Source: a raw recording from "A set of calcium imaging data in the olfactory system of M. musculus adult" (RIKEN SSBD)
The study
The dataset holds in vivo two-photon GCaMP recordings from sensory neurons, their axon terminals in glomeruli, and mitral/tufted cells of adult mice. It compares activity during nasal airflow and during odors at several dilutions.

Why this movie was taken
It is one trial of a concentration series that includes blanks and mixtures labelled for valeraldehyde or benzaldehyde. Here a tracheotomized mouse gets a valeraldehyde-containing mixture at 1:8100 (odor and dilution inferred from the label 'Varmix8100'; proportions unknown). GCaMP3 reports calcium in mitral/tufted cells, probably dendrites in glomeruli (inferred). Artificial sniffing, one cycle per 0.6 s (inferred). Odor onset is not recorded; about 55 s is an estimate from signal timing in sampled trials of the series. Both panels show the same 509 x 24 µm strip. Top: gray fluorescence, lightly smoothed. Bottom: dF/F against the 48-53 s mean, blurred; black no change, red +30%, yellow +80%, white +150% or more, blue -25%, cyan -50%. Detector offset is not subtracted. 207 frames, 0.106 s apart, each the mean of 3 scans, cover 48.0-69.8 s of a 73 s recording. No motion or bleaching correction.

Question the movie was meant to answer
Does fluorescence change along the strip during this trial and, if so, where, when and in which direction?

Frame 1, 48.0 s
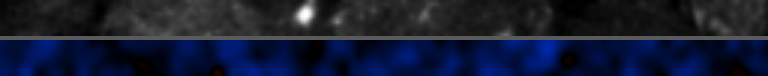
The strip crosses the glomerular layer of a mouse olfactory bulb, where the rounded, textured territories separated by darker gaps are probably glomeruli filled with GCaMP3-labelled mitral and tufted cell dendrites. The small, very bright body between two of them could be a tufted cell soma or a thick dendrite cut across; its brightness alone does not show that it is active.

From other work, each glomerulus gathers axons of sensory neurons expressing one receptor type. Their glutamate excites the mitral/tufted dendrites, calcium enters, and GCaMP3 brightens, while periglomerular and other interneurons can hold the same cells down. Airflow alone can also drive sensory neurons, partly through mechanosensitivity, so the output cells may follow the sniff before any odor arrives. The trial asks how a dilute valeraldehyde-containing mixture changes that activity, upward or downward, and in which glomeruli.

At this moment the bulb is in its pre-odor state, and no glomerulus stands out as activated. Calcium signal sits modestly below the baseline mean along nearly the whole strip, in the gaps as well as the glomeruli. That shared dip may be a trough of a sniff-locked rhythm, but one frame cannot separate this from slight tissue movement in depth.

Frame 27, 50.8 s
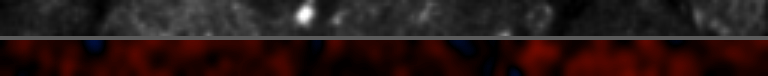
The mitral/tufted network is still idling before odor, but it idles in time with the artificial sniff. Calcium signal in every territory rises and falls about once per 0.6 s, by roughly 3-6% each way, without settling at a new level. Inhaled air rhythmically driving sensory neuron input would produce this, and in a tracheotomized mouse the sniff is set by the pump rather than by breathing.

The swings are not simultaneous. The neighbour across the very bright body crests first, and the broad glomerulus follows by roughly 0.1 s. Near 49 s the broad glomerulus is therefore at its crest while the neighbour is already falling, and about 0.4 s later the neighbour is rising again while the broad one is at baseline. Glomeruli probably differ in how early in the sniff their receptor neurons or local circuits respond. The rise at 50.8 s also includes the dim territory and gaps, so some shared movement or neuropil signal remains possible.

The small ring with a dark centre is probably a juxtaglomerular or tufted cell soma, its nucleus excluding GCaMP3.

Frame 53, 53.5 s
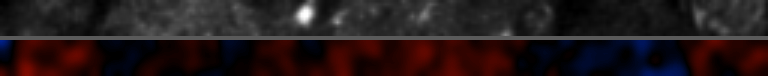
The bulb is still in its pre-odor, sniff-locked rhythm, and the signs that neighbouring glomeruli are out of step have strengthened. Calcium signal in both the broad glomerulus and the neighbour across the bright body completes a full swing every 0.6 s; neither stays up or down between sniffs. The neighbour turns first each time. It is already up at 51.7 s while the broad glomerulus is still low. After the strip-wide trough at 52.1 s it crests at 52.3 s and is nearly back to baseline by 52.6 s, when the broad glomerulus is at its own crest. Now, at 53.5 s, it is rising into the next sniff while the broad one is only passing baseline.

The lead is about 0.1 s, one sixth of a sniff, and recurs cycle after cycle along glomerular borders, so pure movement in depth or noise explains it poorly. Probably each glomerulus's receptor neurons, or local inhibition, set a different phase relative to airflow; in anesthetized mice, sensory input and bulb output neurons are known to lock to inhalation (PMC7378796). No sustained change or odor response has appeared.

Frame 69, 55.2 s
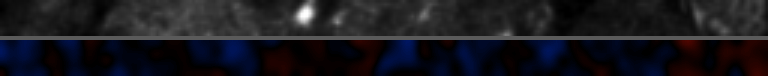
The glomeruli are still following their separate pre-odor phases, and a pattern is clear in which ones move together. The territory on the broad glomerulus's far side and the neighbour across the bright body rise and fall almost as one, although they are not adjacent, and both lead the broad glomerulus between them by nearly 0.1 s. At 53.8 s calcium signal in the broad glomerulus was still raised while its neighbour had dipped. Both were up at 54.3 s, the broad one most. At 54.7 s the neighbour, having dipped slightly, was rising into the next sniff while the broad one was still near baseline. Two separated territories moving together around one out of step fits input timing set by receptor type better than tissue movement, though inhibition between glomeruli could contribute.

Signal has now fallen below baseline in much of the strip. This is close to the estimated odor onset, but the dip is no deeper than earlier troughs, so it is not evidence of odor suppression. The glomerulus beyond the dim territory swings with the sniff too; its border averages slightly above baseline, which could be modest tonic drive or slow drift in depth.

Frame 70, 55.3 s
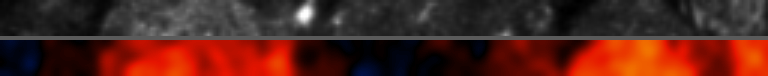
Mitral/tufted dendrites in three glomerular territories have abruptly taken up calcium, probably the bulb's first response to odor-laden air. Within one 0.1 s frame, the broad glomerulus goes from slightly below baseline to about 30% above it. The dim territory rises most, by about 45%, and the glomerulus beyond it by nearly 40%. This far exceeds the pre-odor swings and falls near the estimated odor onset.

The rise follows glomerular borders, while the neighbour across the bright body stays near baseline and the bright body itself barely changes; tissue movement would not select this way. Probably receptor neurons sensitive to the mixture fired together on one inhalation, releasing glutamate onto their own glomeruli. A blank trial of the series shows much smaller rises in these glomeruli at nearly the same time, so residual odor or the switch in flow may add a little. The three start too close together to rank.

The dim territory, earlier treated as possible neuropil, now shows a rounded outline and is better read as a glomerulus with low resting fluorescence. No clear suppression accompanies the rise, and whether it lasts is still unknown.

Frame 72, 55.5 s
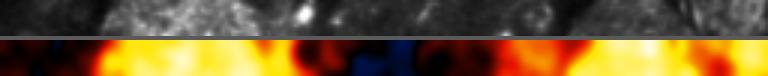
The odor-driven dendrites are still loading calcium within what is probably a single sniff. Over about 0.2 s the broad glomerulus climbs in two large, slightly shrinking steps, from roughly +30% through +75% to just above +100%. The dim glomerulus goes a little higher still, and the one beyond it also nearly doubles its baseline. Continued receptor neuron firing probably sustains the climb, but GCaMP3 responds slowly, so part of it may be the indicator catching up with a brief burst.

The ring-shaped soma and the tissue around it form a fourth responding zone. They had begun to rise at 55.3 s, by a little over 10%, and now reach roughly +50%. Their climb is smaller but not later: it runs in proportion to that of the broad glomerulus. A less responsive gap separates them from the dim glomerulus, so spilled light alone is unlikely. The soma may belong to a tufted or juxtaglomerular cell driven by a responding glomerulus, its smaller signal reflecting weaker input.

Much of the neighbour across the bright body stays near baseline. Its slightly negative patch is no deeper than earlier troughs, so lateral inhibition is not shown.

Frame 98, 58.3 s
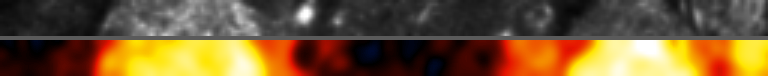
The odor response has become sustained, renewed on each inhalation: the same mitral/tufted territories keep their calcium high for almost 3 s, with a fresh pulse every 0.6 s riding on the plateau. The broad glomerulus crests near 56.0, 56.6, 57.2, 57.8 and 58.4 s. GCaMP3's slow decay probably bridges the gaps between sniffs.

The plateau is not equal everywhere. The broad glomerulus peaks at 56.0 s near +140%, then eases to roughly +100%. Tissue between it and the bright body falls further, to about +50%. The dim glomerulus holds close to its maximum, while the one beyond it and the ring-shaped soma slip from their early peaks. Receptor adaptation or feedback inhibition onto sensory terminals could cause these declines at different strengths.

The neighbour across the bright body and the territory beyond the broad glomerulus keep their small rhythm around baseline, without suppression below it. They now dip and recover together with the responders, as at 56.9 and 57.2 s, whereas before odor they led the broad glomerulus by nearly 0.1 s. Their own timing has barely moved; it is the broad glomerulus that now responds earlier in the sniff, as stronger odor drive could make it do.

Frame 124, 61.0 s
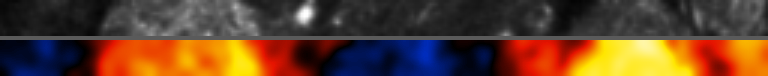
The odor response is becoming less even: the broad glomerulus's mitral/tufted dendrites are losing calcium while those of the dim glomerulus hold near +100% or more. Sniff by sniff, the broad glomerulus's crests shrink from about +105% to +80%, and between them it reaches about +55% by 61.0 s. The glomerulus beyond the dim one and the ring-shaped soma's surroundings decline more modestly. Receptor adaptation or presynaptic inhibition probably weakens some inputs faster than others; the dim glomerulus's stability argues against bleaching or drift in depth affecting everything equally.

The neighbour across the bright body and the territory beyond the broad glomerulus keep their 0.6 s swings, but the swings sink slowly. The neighbour's crests fall from about +5% to -3%, and its trough at 61.0 s averages about -8%, no deeper than the deepest pre-odor troughs. In a blank trial of the series the same glomerulus sits about 10% above baseline at this time, so odor may be holding it down. Lateral inhibition is one candidate, reduced receptor input another; in other recordings, suppressed mitral/tufted calcium usually accompanied reduced glutamate (PMC8059884).

All territories still crest almost together, so the broad glomerulus keeps the earlier sniff timing it took on with odor.

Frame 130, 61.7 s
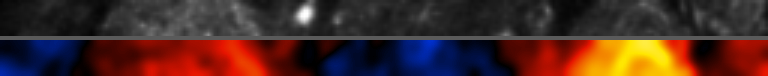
The responding glomeruli go through one more sniff-driven calcium pulse and then lose much of their signal together. From a low near 61.1 s, signal edges up in almost every territory by 61.3 s, with the dim glomerulus exceeding +100%, then falls. By 61.7 s the broad glomerulus has dropped from about +60% to just above +20%, and the one beyond the dim glomerulus as far. The dim glomerulus, until now the stable one, slips to roughly +70-80%, and the ring-shaped soma's surroundings halve.

The quiet neighbour across the bright body returns to baseline at 61.3-61.4 s, then sinks back to about its earlier low. Its negative signal is therefore partly the ordinary 0.6 s sniff rhythm, which weakens the case for steady lateral inhibition.

Since only the responders end well below their previous low, odor drive is probably waning, most likely because odor delivery ended: in a blank trial of the series the weak rise that began near odor onset also starts to collapse at about this time. The loss is too selective for movement or one weak sniff to explain easily.

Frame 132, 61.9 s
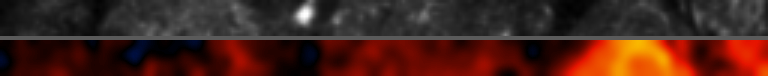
The strip's glomeruli now change in opposite directions: the odor-driven dendrites keep losing calcium while the quiet ones gain it. Over 0.2 s the broad glomerulus falls from just above +20% to near baseline, with small patches just below, and the ring-shaped soma's surroundings also nearly reach baseline. The dim glomerulus declines more slowly, to roughly +50-60%, so its input probably lasts longer or its larger calcium load takes longer to clear.

The neighbour across the bright body stays low until 61.8 s, then rises within one frame to nearly +15%. The territory beyond the broad glomerulus climbs slightly above baseline with it, and the glomerulus beyond the dim one partly rebounds. Opposite changes in adjacent glomeruli argue against movement alone.

This upswing comes on schedule for the 0.6 s sniff, a rhythm the quiet territories never lost, but the neighbour's jump is larger than any single step it made before odor. It may therefore be escaping an odor-linked restraint, such as lateral inhibition or reduced input, as the responders fade. A single upswing cannot establish this.

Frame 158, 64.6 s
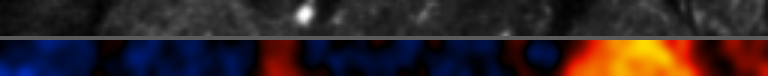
The odor response has narrowed to one strongly active glomerulus: mitral/tufted dendrites of the dim glomerulus stay loaded while those of the broad one now ride the sniff around baseline, from about -10% at 62.4 s to +5-8% on crests near 63.8 s. The dim glomerulus still pulses every 0.6 s, between about +50-65% and +80-90%. Averaged over each sniff it falls to nearly +55% by 62 s, recovers to about +75% by 63 s, then eases. That recovery outlasts single sniffs and is absent from the broad glomerulus, so it probably needs fresh calcium entry: its receptor neurons may keep firing to residual odor, or local circuits prolong the drive.

The neighbour across the bright body rebounds. Its crests reach about +20% at 62.0-62.6 s, its mean stays above +10% until about 63.5 s, and it returns near baseline by 64 s. A blank trial shows no such rebound, so release from an odor-linked restraint, whether inhibition or reduced receptor input, is a reasonable guess.

The glomerulus beyond the dim one keeps smaller pulses, up to +40%. The tissue between the broad glomerulus and the bright body also stays positive, averaging near +15-20%, so it may be a separate unit.

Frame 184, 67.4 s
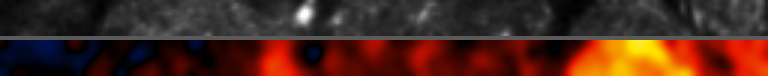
The dim glomerulus's mitral/tufted dendrites remain the only strongly active output, pulsing with every 0.6 s sniff while slowly losing calcium. Averaged across the glomerulus, crests slip from about +80% at 65.0-65.6 s to about +65-70%, and troughs from just above +50% to about +40%. They never approach baseline, more than 5 s after the broad glomerulus fell silent, so lingering odor or prolonged local excitation probably still drives them.

The quiet neighbour swings between about +10% and -5%; the broad glomerulus does so around baseline, at most +9%. All swing at the sniff period, which in a tracheotomized mouse is set by the artificial airflow rather than breathing. The neighbour still crests about 0.05 s before the broad and dim glomeruli, an offset that movement of the whole tissue would not give. Sniff-locked input is therefore the better explanation, though a small shared movement cannot be excluded.

A negative pocket on the bright body's far flank fits a sideways shift of only about 0.1 µm at a steep brightness edge. That shift is too small to produce the positive tissue on the body's other side, still averaging +15-20%, so a separate, weakly active unit remains plausible.

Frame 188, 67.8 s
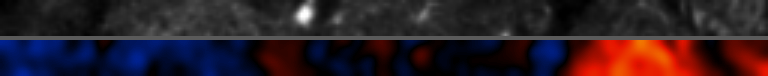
The dim glomerulus's mitral/tufted dendrites are still the only strongly active output, riding through another strip-wide downswing. Nearly all the fall comes between 67.4 and 67.7 s and levels off by 67.8 s, the falling half of a 0.6 s sniff. Averaged across each territory, the dim glomerulus drops from roughly +65% to +37%, the glomerulus beyond it from about +35% to +10-15%, and the quiet neighbour from about +12% to baseline. The broad glomerulus slips to about -7%, with no sign of its odor response returning.

Total fluorescence shrinks by about 13-18% in the first three and by about 10% in the broad glomerulus, so some shared movement could contribute. But the swing keeps the sniff period and the neighbour's slight lead over the broad glomerulus, and a tracheotomized mouse's breathing does not set that period, so a sniff-locked fall in input is the likelier main cause. One trough does not show the dim glomerulus's odor drive ending, nor the broad one being inhibited.

The positive tissue beside the bright body fades from nearly +30% to about +7% in the same downswing, as a sniff-driven unit would.

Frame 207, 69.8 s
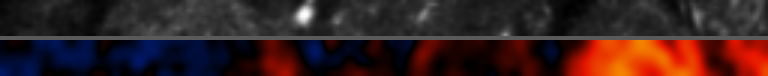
The dim glomerulus's odor response is fading but not over. Averaged across the glomerulus, its mitral/tufted dendrites reach just above +60% on the crest at 68.0 s and about +50% at 69.2 s, against +80% near 65 s, while troughs sink from about +35% to under +30% at 69.6 s. Its drive is therefore probably waning slowly, from residual odor or prolonged local excitation, and outlasts the recording shown.

Swings still run along the whole strip at the 0.6 s sniff, with troughs near 67.8, 68.4, 69.0 and 69.5 s. At 69.5 s the quiet neighbour drops to about -10% and the glomerulus beyond the dim one to about +10%, then both recover, so neither change is lasting.

The broad glomerulus and the territory beyond it mostly stay a few to 15% below baseline. The latter never responded, and in a blank trial both also end slightly low, so slow drift or bleaching explains this better than post-odor suppression. Across the trial, the clear odor effect is glomerulus-selective excitation of unequal duration; suppression of the neighbour during odor is suggested by the contrast with the blank, but its mechanism is unproven.

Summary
In the olfactory bulb, sensory neuron axons release glutamate onto mitral/tufted dendrites within each glomerulus; calcium enters and GCaMP3 brightens, while interneurons can restrain the same cells. From 48.0 to 55.2 s, every glomerulus fluctuated mildly around baseline once per 0.6 s artificial sniff, the neighbour across the bright body and the territory beyond the broad glomerulus cresting nearly 0.1 s before the broad one. At 55.3 s, dendrites of the broad glomerulus, the dim glomerulus and the one beyond it abruptly gained calcium, with a smaller rise around a ring-shaped soma. The broad and dim glomeruli more than doubled their signal, renewed each sniff, and the broad one's sniff timing moved earlier. Their responses then diverged: the broad glomerulus sagged from about 56 s and, after a steep fall from 61.4 s when odor probably ended, reached baseline near 62 s. The dim one stayed active but faded slowly, averaging about +30-45% in its last sniff. The glomerulus beyond it kept a weaker, pulsing signal. The neighbour and the territory beyond the broad glomerulus never showed the excitatory response; the neighbour sank slightly during odor and rebounded after it.

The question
Yes for excitation; only partly for decreases. Mitral/tufted calcium is near baseline at 55.2 s, rises at 55.3 s in three glomerular territories, and is clearly patterned at 61.0 s, with responders beside non-responders. By 64.6 s the broad glomerulus is near baseline while the dim one remains strongly active, as it still is, more weakly, at 69.8 s. Downward changes are modest: the neighbour averaged about -5% per sniff near 61 s, with troughs of -8 to -10%, no deeper than before odor. A blank trial of the series, however, shows that glomerulus about 10-15% above baseline in the same window, so odor may remove drive it would otherwise have. The blank also raises the broad and dim glomeruli by about 30-40%, probably from residual odor or a flow change, but their rises here are about three times larger or more, and only the odor trial leaves the dim glomerulus active afterwards. Stimulus timing was not recorded, and only one blank was compared.

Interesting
1. The dim glomerulus's response outlasts the broad one's by almost 8 s. Its receptor neurons may be more sensitive to residual odor, or local excitation may prolong its output. In stronger valeraldehyde-mixture trials of the series (1:900 and 1:300) the broad glomerulus sags sooner, within a few seconds, while the dim one persists, so adaptation of its input at higher concentration is a candidate; glutamate input to other glomeruli can behave this way (PMC8059884). Imaging sensory axon terminals and mitral/tufted dendrites together, with odor measured at the nose, would separate these.

2. Before odor, the broad glomerulus lagged the territories on both sides by nearly 0.1 s, about one sixth of a sniff. During odor it advanced by about that much, so all crested almost together; in the blank the neighbour's lead stayed near 0.07 s. Receptor type may set airflow timing and odor shift it. Confidence is moderate. Varied sniff rates, stopped airflow and more trials would test it.

3. The neighbour across the bright body sank while adjacent glomeruli were active, then jumped to nearly +15% at 61.9 s and crested at +20% over the next second; the blank has no such rebound. This could be release from lateral inhibition, or recovery of its own receptor input after the mixture suppressed it. Confidence is low to moderate. Repeated trials, terminal imaging and local GABA receptor blockade would help.

